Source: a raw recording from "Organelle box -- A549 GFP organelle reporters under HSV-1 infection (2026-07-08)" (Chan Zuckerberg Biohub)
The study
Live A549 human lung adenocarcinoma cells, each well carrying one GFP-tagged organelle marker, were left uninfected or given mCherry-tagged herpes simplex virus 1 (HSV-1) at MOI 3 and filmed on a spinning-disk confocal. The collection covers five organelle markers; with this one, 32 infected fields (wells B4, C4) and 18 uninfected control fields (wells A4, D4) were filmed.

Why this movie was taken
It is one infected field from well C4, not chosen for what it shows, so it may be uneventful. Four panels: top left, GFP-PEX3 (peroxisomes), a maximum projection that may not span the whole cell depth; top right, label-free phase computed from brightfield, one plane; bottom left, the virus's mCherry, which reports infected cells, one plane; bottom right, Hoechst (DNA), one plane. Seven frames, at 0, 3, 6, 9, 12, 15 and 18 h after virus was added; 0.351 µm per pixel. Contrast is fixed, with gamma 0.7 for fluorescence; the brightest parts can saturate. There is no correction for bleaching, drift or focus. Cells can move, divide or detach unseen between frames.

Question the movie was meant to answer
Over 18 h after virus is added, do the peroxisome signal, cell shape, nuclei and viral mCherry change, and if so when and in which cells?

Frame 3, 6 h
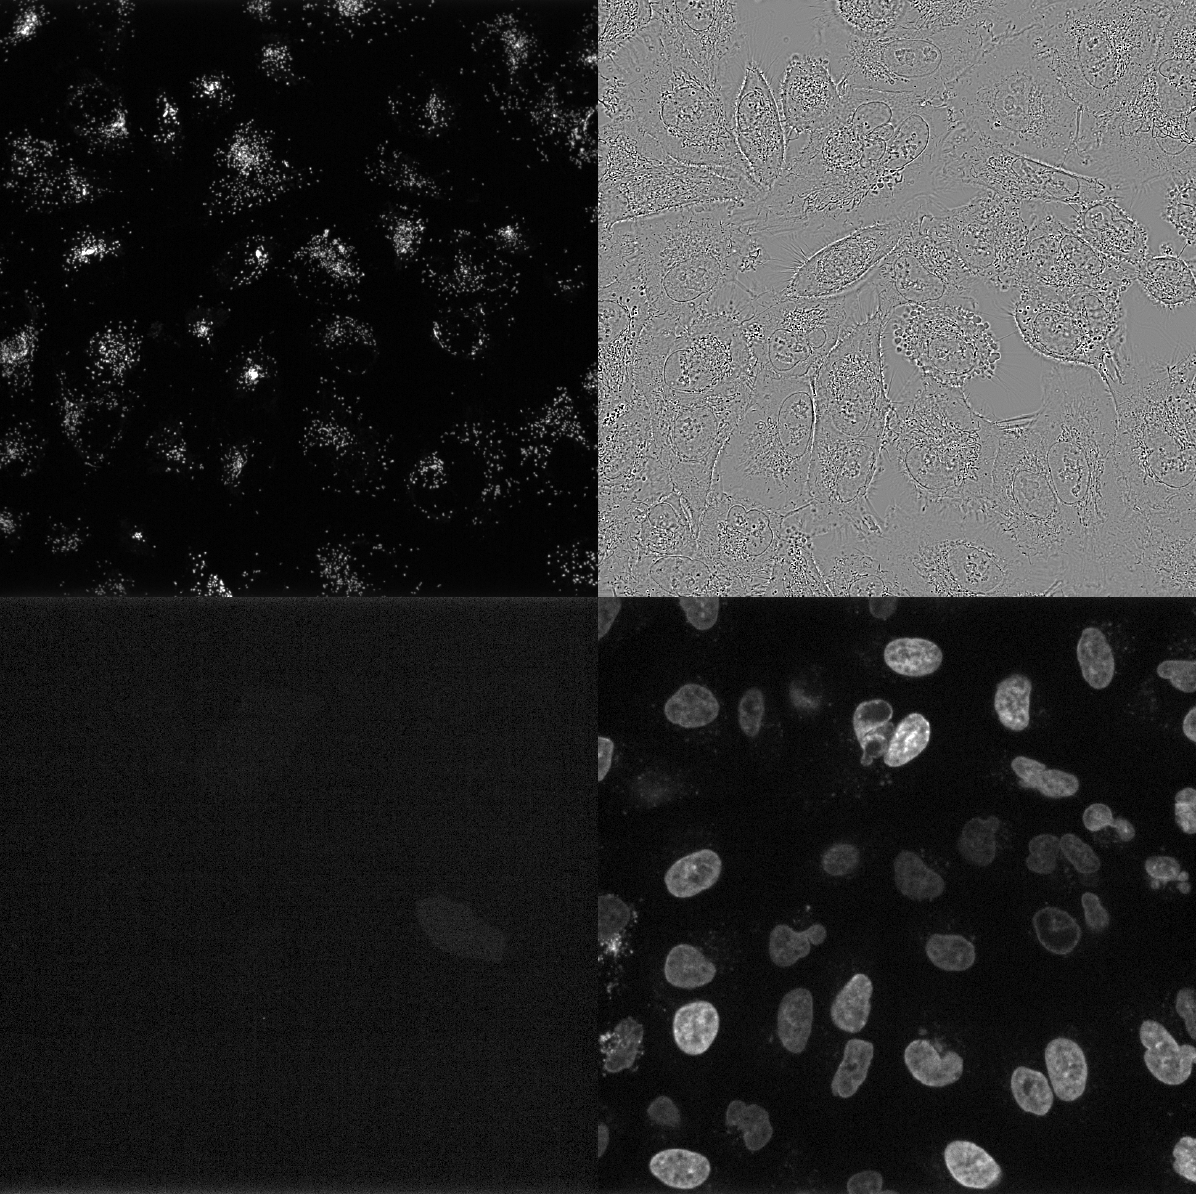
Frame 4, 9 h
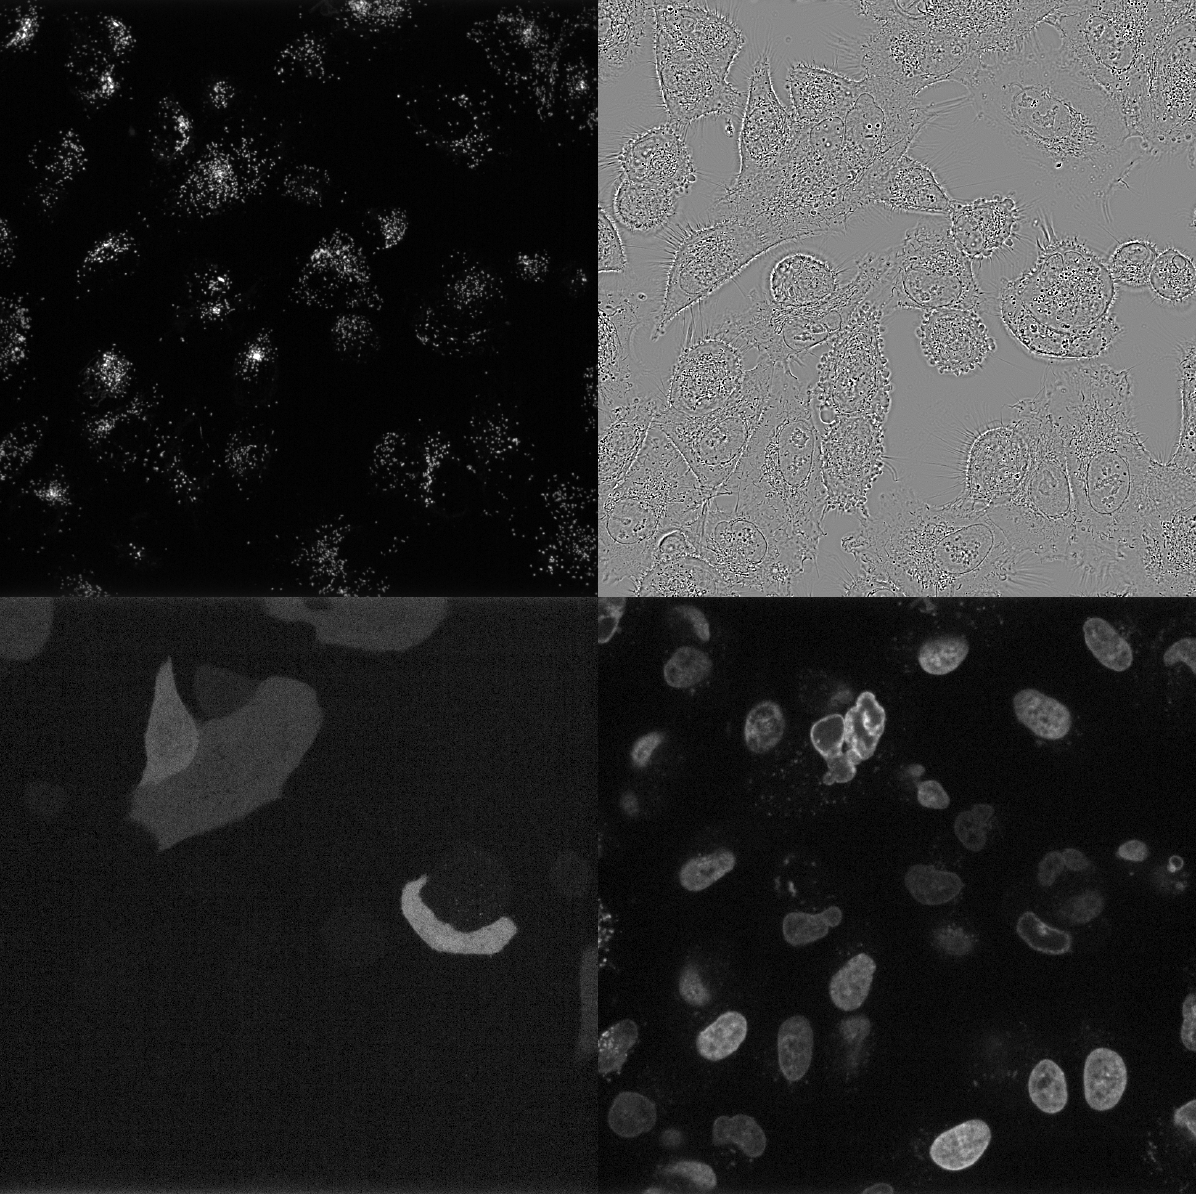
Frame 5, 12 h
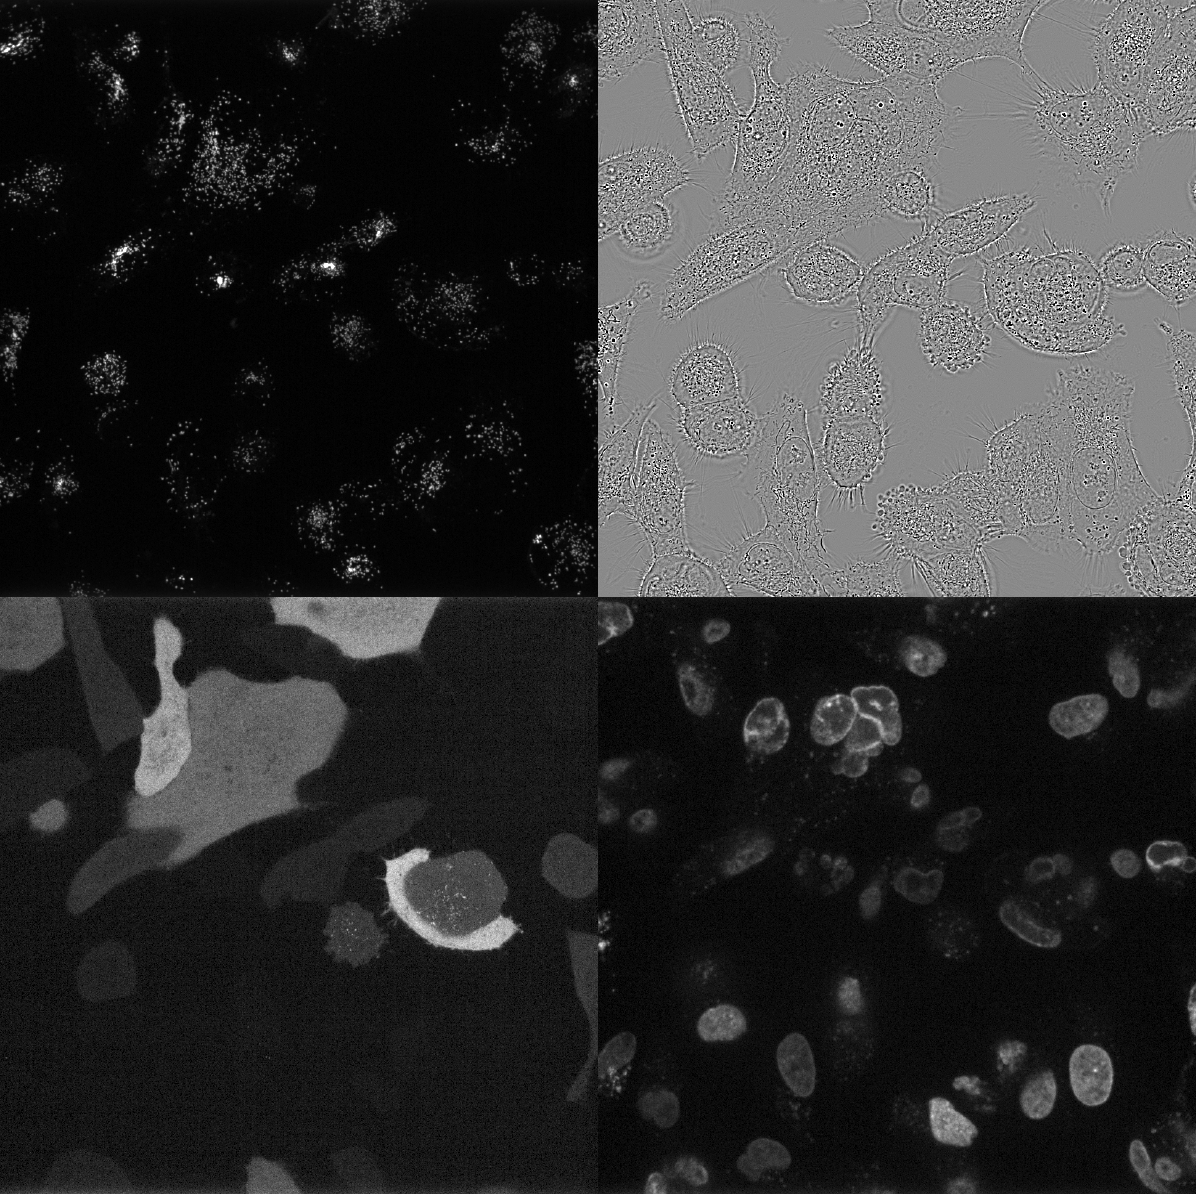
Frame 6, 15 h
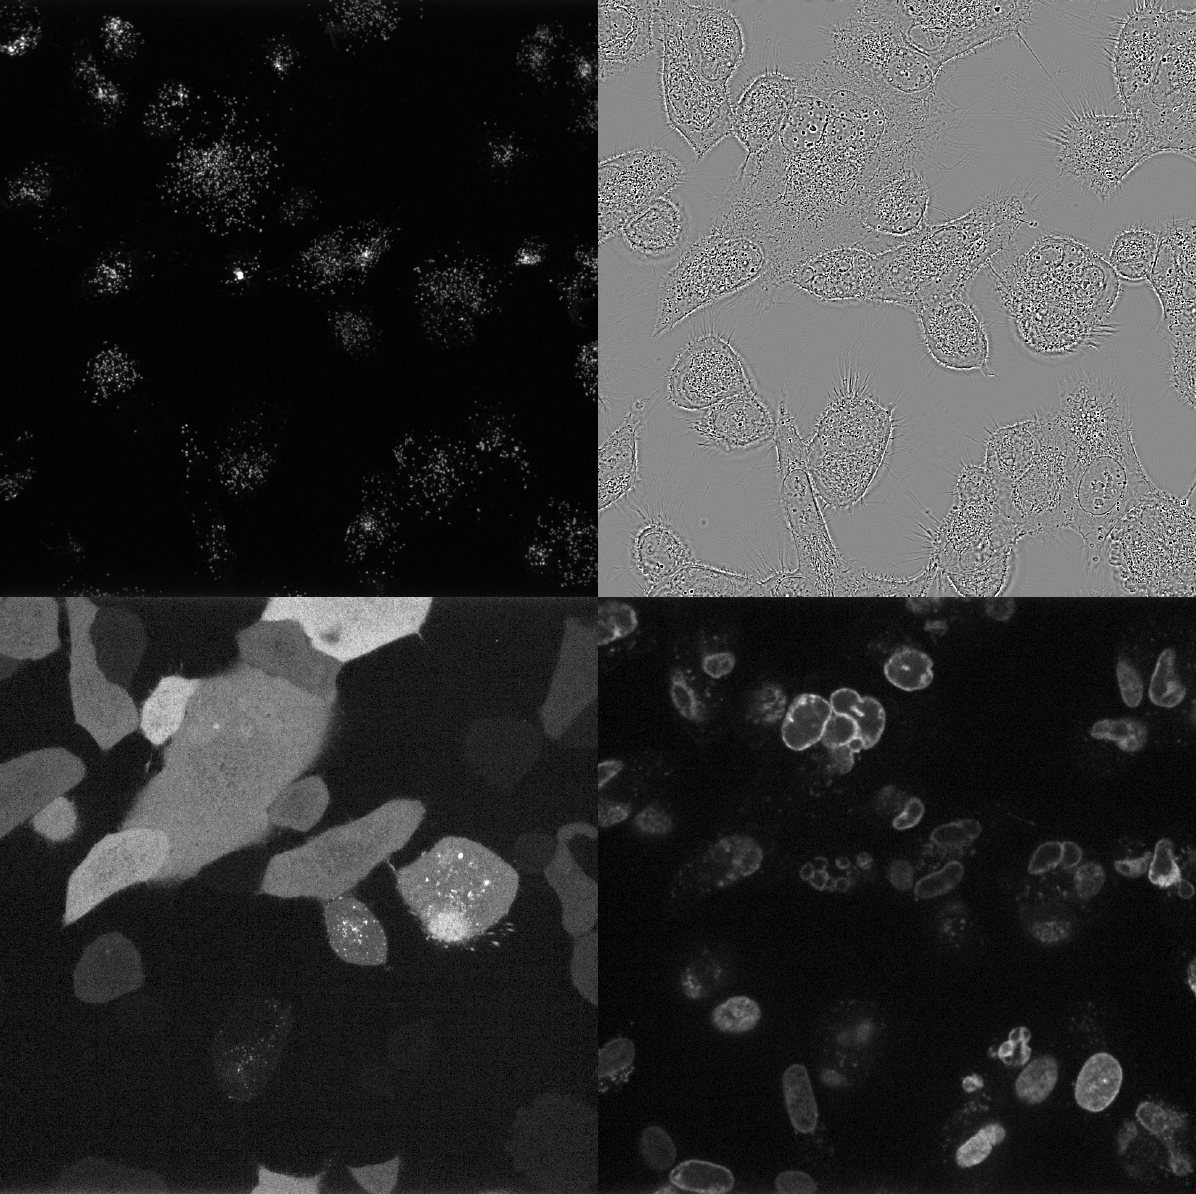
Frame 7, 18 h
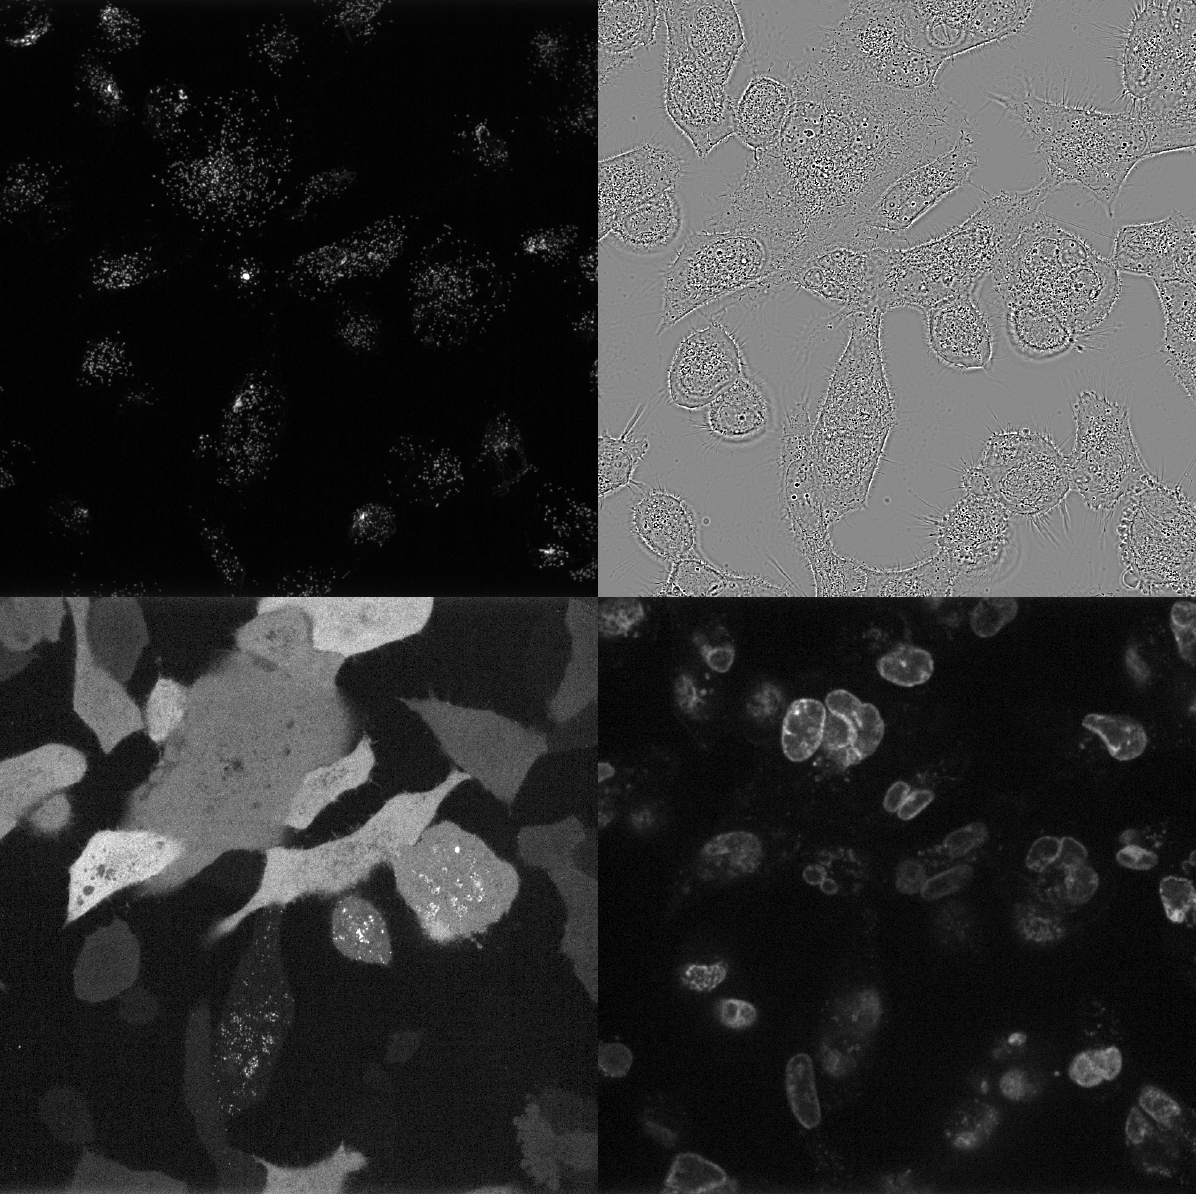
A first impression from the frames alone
MCherry specks accumulate in a cell with very little diffuse viral reporter. Seen: the ovoid cell gains many bright specks by 15-18 h while its diffuse mCherry remains low, whereas the bright binucleate and spindle cells have few or none. Specks therefore do not scale with reporter expression. Inference: the cell could be engulfing debris from infected cells and holding acid-resistant mCherry in lysosomes, or routing viral protein into autophagosomes and restricting infection. Specks are essentially absent from uninfected fields, which argues against lipofuscin. If the mCherry is fused to a virion protein, assembly sites or incoming particles are also possible; the construct is not specified.

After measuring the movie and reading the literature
Red viral-reporter specks in a few infected cells
About 7 of 103 sampled cells in four herpes-infected fields held clear red specks at 18 h, two of them with very little overall red signal, and none appeared in two uninfected fields; what the specks are, and whether very bright cells hide similar ones, was not tested or could not be seen.

What cannot be tested comes first: this movie has no marker for lysosomes, autophagosomes or capsids, the mCherry construct is not named, and mCherry is a single plane. The cause of the specks is therefore open.

What is seen is limited and clear. The ovoid cell gains 2, 7 and 34 detectable specks at 12, 15 and 18 h while its diffuse mCherry reaches only about twice background. Two round cells, far brighter overall, have 13 and 14; the similarly bright binucleate cell has none. Sampling one interior disc in each of 103 cells from four infected fields gives 9 speckled, of which I discount 2 at bright edges, leaving 7; the same positions in two uninfected fields give none. One disc per cell under-counts. Only 2 of 30 low-signal cells resemble the ovoid.

The first reader's wider statement, that specks do not scale with reporter, is weaker than it looks. The ovoid's specks, pasted into other cells, were recognised in 43 of 43 dim or moderate cells, 6 of 24 brighter ones and 0 of 13 of the brightest. Absence from the spindle is therefore uninformative for small specks. With one absolute threshold the count rises weakly with reporter (rho 0.23, p 0.019). What survives is narrower: cells of similar brightness differ, and specks can occur with little diffuse signal.

Could imaging produce this? Not wholly: noise and hot pixels are excluded by the controls, and display gamma was undone. But a single plane chooses which vesicles are visible, and speckled cells tend to have blurrier nuclei (p 0.05), so focus may shape which cells look speckled. The peroxisome panel is a projection, which weakens the lack of overlap with specks; that test would notice 25% overlap but not 10%.

Engulfment of large debris is disfavoured: no labelled object over 37 µm² vanished, and the test found all 97 erased controls. Several speckled cells do touch brighter ones, so small-scale transfer remains possible. Restriction of infection is not a rule, because two speckled cells have the nuclear remodelling of infected neighbours; for the ovoid it is undecided, and its rising signal would also fit late infection.

My preferred inference, at about 40%, is the cell's own reporter held in lysosomes, where mCherry is known to persist. Viral assembly sites fit the partial rings at 18 h and are the closest rival. The nearest paper opened, PMC13399571, shows LC3-positive mCherry puncta without virus, so the phenomenon is probably a familiar one in a new setting.

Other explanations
1. Viral assembly sites or a virion-fused reporter, about 25%. For: late timing, clusters and partial rings at 18 h. Against: reporter fills the cell; the binucleate cell has none of the large specks, but small ones would mostly be missed.
2. Uptake from neighbours, about 20%. For: the large round cell, the B4_10 right cell and the dim B4_6 cell touch brighter cells. Against: no labelled object over 37 µm² vanished at 9-18 h in four fields (control erasures found 97 of 97), and at most 1.2% of bright pixels lacked a nearby successor; the C4_5 cell at onset is 65 µm from any twice-brighter region; the ovoid at 15 h is about 20 µm from other labelled signal. Small debris, vesicles and soluble protein are not excluded.
3. Focus height or sampling, about 10%. For: speckled cells have blurrier Hoechst edges (median 5.5 against 6.9, p 0.05, n 9 and 94). Against: some speckled cells have in-focus nuclei.
4. Infection-induced autofluorescence, about 4%: absent from uninfected fields, untested in infected cells.
5. Incoming particles, about 1%: none at 0-6 h.

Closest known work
Nearest opened: PMC13399571 (passages): mCherry puncta with LC3B in HeLa and HepG2 cells; plasmid expression, no virus. What is left as new is only that such specks occur in some HSV-1-reporter A549 cells, some with low diffuse signal; their identity is unproven.
PMC3931630 (passages) and PMC9385206 (passages): red fluorescent proteins persist in lysosomes; no virus.
PMC6401484 (passages): LC3 clusters mainly in HSV-1 antigen-negative neurons; different cells and marker.
PMC12716837 (passages): gM-mCherry at HSV-1 assembly membranes; a membrane fusion, not cell-filling.
PMC6570482 (passages): variable HSV-1 expression between cells; no specks in the passages read.
PMC12153267, PMC10901367 (abstracts only): heterogeneous HSV-1 reporter expression.
PMC4482649 (opened, words sought not found).

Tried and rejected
Watershed per-cell statistics discarded for over-splitting; they had given density-reporter rho 0.40 at 15 h and 0.15 at 18 h, which runs against independence, and no difference in contact with brighter neighbours (0.83 against 0.82; 0.75 against 0.82).
Nearest-brighter-region distances for the dim cells (ovoid 0.7, large round 0.4, B4_6 0.4 µm) conflict with the 20 µm for the ovoid; the measure may pick up the cell's own specks or brighter parts, so it is not used for the ovoid, while contact is plain by eye for the other two.
Colocalisation with Hoechst and phase: small positive values in some regions (Hoechst z up to 2.7 in the ovoid at 18 h, phase up to 2.9), not reproducible and not calibrated.
Not runnable: speck tracking (3 h frames), marker staining, second focal plane. First speck script returned nothing.

